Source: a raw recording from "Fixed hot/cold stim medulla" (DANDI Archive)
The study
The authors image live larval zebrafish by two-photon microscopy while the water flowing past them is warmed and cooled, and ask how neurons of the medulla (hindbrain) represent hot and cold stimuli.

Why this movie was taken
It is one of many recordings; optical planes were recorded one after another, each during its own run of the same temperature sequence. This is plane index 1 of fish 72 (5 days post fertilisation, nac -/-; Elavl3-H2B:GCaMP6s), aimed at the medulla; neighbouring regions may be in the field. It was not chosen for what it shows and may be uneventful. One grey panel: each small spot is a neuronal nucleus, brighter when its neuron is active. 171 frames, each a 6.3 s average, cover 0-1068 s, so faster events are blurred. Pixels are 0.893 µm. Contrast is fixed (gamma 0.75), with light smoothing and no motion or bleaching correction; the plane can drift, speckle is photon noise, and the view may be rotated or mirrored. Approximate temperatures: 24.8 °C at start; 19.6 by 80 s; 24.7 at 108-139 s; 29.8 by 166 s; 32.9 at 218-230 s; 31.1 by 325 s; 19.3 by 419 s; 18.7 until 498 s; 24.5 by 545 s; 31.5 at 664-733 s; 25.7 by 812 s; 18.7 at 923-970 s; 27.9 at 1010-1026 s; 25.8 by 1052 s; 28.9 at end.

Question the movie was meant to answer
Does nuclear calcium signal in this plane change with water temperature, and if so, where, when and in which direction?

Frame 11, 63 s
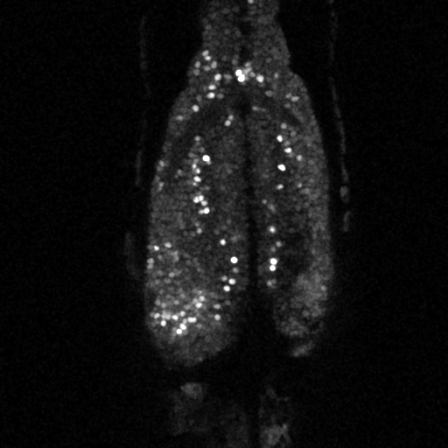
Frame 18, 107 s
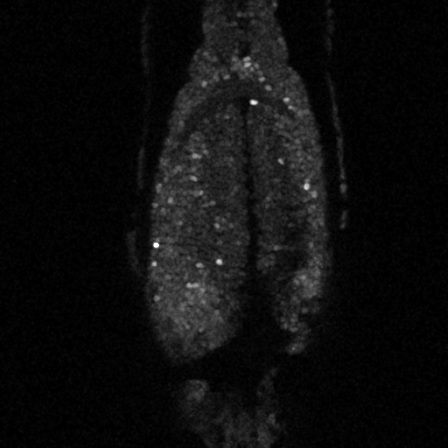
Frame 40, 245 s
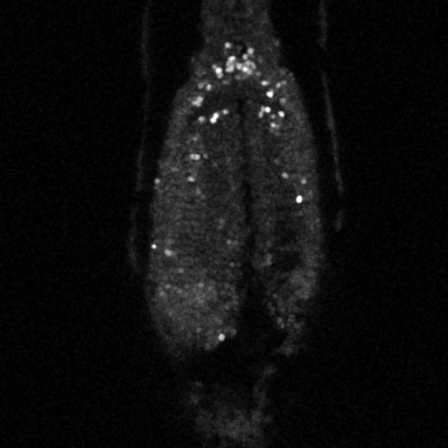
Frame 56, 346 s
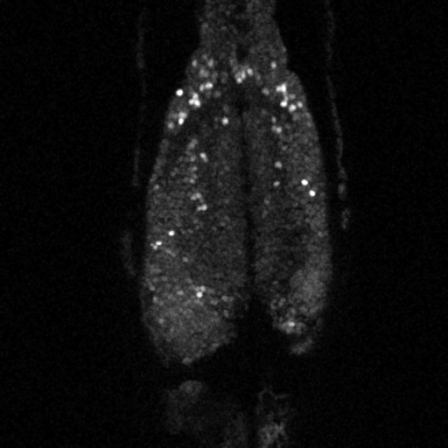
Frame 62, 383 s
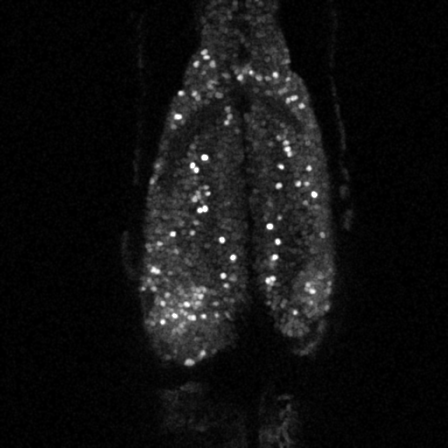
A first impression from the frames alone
Medial rows have two modes, possibly two interleaved cell sets: crowded flashes versus sparse, bright, sustained cells. Seen: in neutral or hot water (182, 214, 302, 609, 729, 1068 s) rows light in pairs across the midline, mostly for a frame or two; at 214, 302 and 1068 s the lit cells are crowded and moderately bright. During cooling (63, 383-427, 898-942 s) well-separated, very bright nuclei switch on in order and stay on. Inference: motor-linked cells and cooling-driven cells may be interleaved, or one set may receive both phasic motor and tonic cold drive.

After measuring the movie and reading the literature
Same hindbrain cells flash when warm, glow cold
In one optical plane of one young zebrafish, most of the hindbrain cells that flash briefly in neutral or warm water are the same cells that stay lit in cold water; they looked like two sets partly because the tissue shifts in depth as the water temperature changes.

Two tests that a wide claim needs are missing: no tail record says whether the flashes are swims, and no depth stack shows the true focal plane. Shared nuclei were shown in one plane only, and plane 7 of the same fish came out against it (17/124 vs 20/249 at moderate depth similarity).

In this plane of a 5-day zebrafish hindbrain, two medial rows behave in two ways, as the reader said. In neutral and hot water they flash on both sides for one or two 6.3 s frames, left and right together (r=0.88, 0.65), along with some of the wider field. During three coolings many nuclei stay bright for about 35, 120 and 95 s. Onset order repeats well between coolings 1 and 3 (0.93), less between the others (0.58, 0.44).

The reader's first idea, two interleaved cell sets, fares badly here. The image drifts with temperature (r=0.96) and tissue texture changes with it, so hot and cold frames show different depths. I therefore compared frames at similar depth. There, 58 of 68 flash detections fall on nuclei that are bright in cold, against 30 of 205 neighbouring non-flashing nuclei; outside cooling ramps it is 37 of 46 against 20 of 128. These are repeated sightings of about 15 nuclei, 14 of which pass the cold criterion. Position matching between flash and cold frames also climbs with depth similarity, to the level seen within each mode. The reader's alternative, one set with both phasic and tonic signals, is the best reading in this plane (about 85%). A cold-only minority remains possible: only 15 of 23 cold nuclei flash at matched depth.

Could the processing have produced it? The single uncorrected plane probably produced much of the crowded/sparse contrast. Averaging over 6.3 s may merge repeated bursts into a plateau, and clipping flattens the brightest cold nuclei. Neither makes flashing and cold nuclei coincide, but a nucleus just above or below might be mistaken for the same one.

Cause is untested. Flashes fade in about two frames, so long plateaus suggest continuing activity, unless cold changes the indicator. Separate runs in other planes share event times in the first hot period but mostly not in the second. Planes 4 and 7 repeat the time courses; shared nuclei are not established in plane 4, fish 71 or fish 88.

The record does not discuss this and no source paper was found. The nearest opened paper, PMC10310322, already reports mixed temperature and swim neurons, medial hindbrain swim-start cells and heat-expansion artefacts. What is left as new is narrow: medial nuclei that flash in neutral or hot water and stay active in deep cooling.

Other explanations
1. Two fully interleaved sets (about 8%). Against: 58/68 vs 30/205. A mixed version, a shared set plus a cold-only minority (6-8 of 23 cold nuclei), remains open.

2. Overlap created by vertically adjacent nuclei or loose ROIs (about 10%). The same 3 px window applied to neighbouring non-flashing nuclei gives only 15%. A different nucleus directly above or below stays possible.

3. Flashes are focus jumps (about 3%). Frame-to-frame anatomical correlation is 0.82-0.95 at most flashes, but 0.77 at 163 s. Co-fluctuation with the wider field (0.67-0.68) fits either real broad activity or a small focus or brightness change.

4. Cold brightness is constant nuclei drifting into focus (about 3%). At 810-867 s depth resembles cold frames (about 0.9), yet most cold nuclei are dark.

5. Cold alters indicator brightness or kinetics. Not tested; it could lengthen or raise the plateau, but alone does not explain why neighbours stay dark.

6. Flash drive: swims, or direct thermal input. Separate runs of fish 72 planes peak near the same times in the first hot period (best r 0.58, 0.64 at lag 1 frame, 0.78 at lag 0; null 0.12-0.22 not adjusted for choosing the lag). In the second hot period two of three pairs do not (-0.17, -0.08) and the third peaks at lag 2 (0.57). Undecided.

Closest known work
Nearest: PMC10310322 (opened, passages). Two-photon nuclear GCaMP6s under laser heating (22-30 °C) with tail tracking. Same: neurons driven jointly by temperature and swim starts, swim-start cells enriched in medial hindbrain, cells responding to falling temperature, and scan stabilisation against heating-induced expansion. Left as new: medial nuclei that flash in neutral/hot water and stay active during deep cooling to 19 °C.

PMC12151342 (opened, passages): model predictions for mixed temperature/behaviour neurons; no new recordings, 3 °C range.

PMC6134141 (opened, passages): medial glycinergic hindbrain stripe locked to swimming. Similar position, no temperature; identity with these rows untested.

PMC7318612 (abstract only): z-motion artefacts in single-plane two-photon imaging, in mice.

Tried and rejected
- First nearest-depth match used cold frame 84 with 3 nuclei; matches were near zero (mean 0.16, chance 0.04). Redone with at least 8 nuclei.
- Other movies, wide boxes: flash-to-cold match near chance.
- Flank test: main 46% vs 26%, plane 4 31% vs 18%, fish 71 23% vs 12%, plane 7 11% vs 11%. It dropped frames 35 and 50 of plane 4 and frames 35-36 of plane 7 as brain-wide, so it was not a fair replication test.
- Depth-binned test restoring those frames. Plane 4: 42/143 vs 54/287 (<0.5), 36/113 vs 35/211 (0.5-0.7), 29/38 vs 30/99 (>=0.7, frame 57 only). Plane 7: 30/344 vs 55/640 (<0.5), 17/124 vs 20/249 (0.5-0.7). Fish 71: 130/380 vs 96/542 (0.5-0.7), 30/49 vs 15/110 (>=0.7, frame 59 only). Frames 57 and 59 fall in cooling ramps and may show cold onset, so they are not counted. In the main movie the 0.5-0.7 bin already gives 52/70 vs 24/161, so imperfect depth alone does not explain the weaker result elsewhere.
- The 628-635 s event is brain-wide and matches cold nuclei poorly (0.03-0.10); excluded.

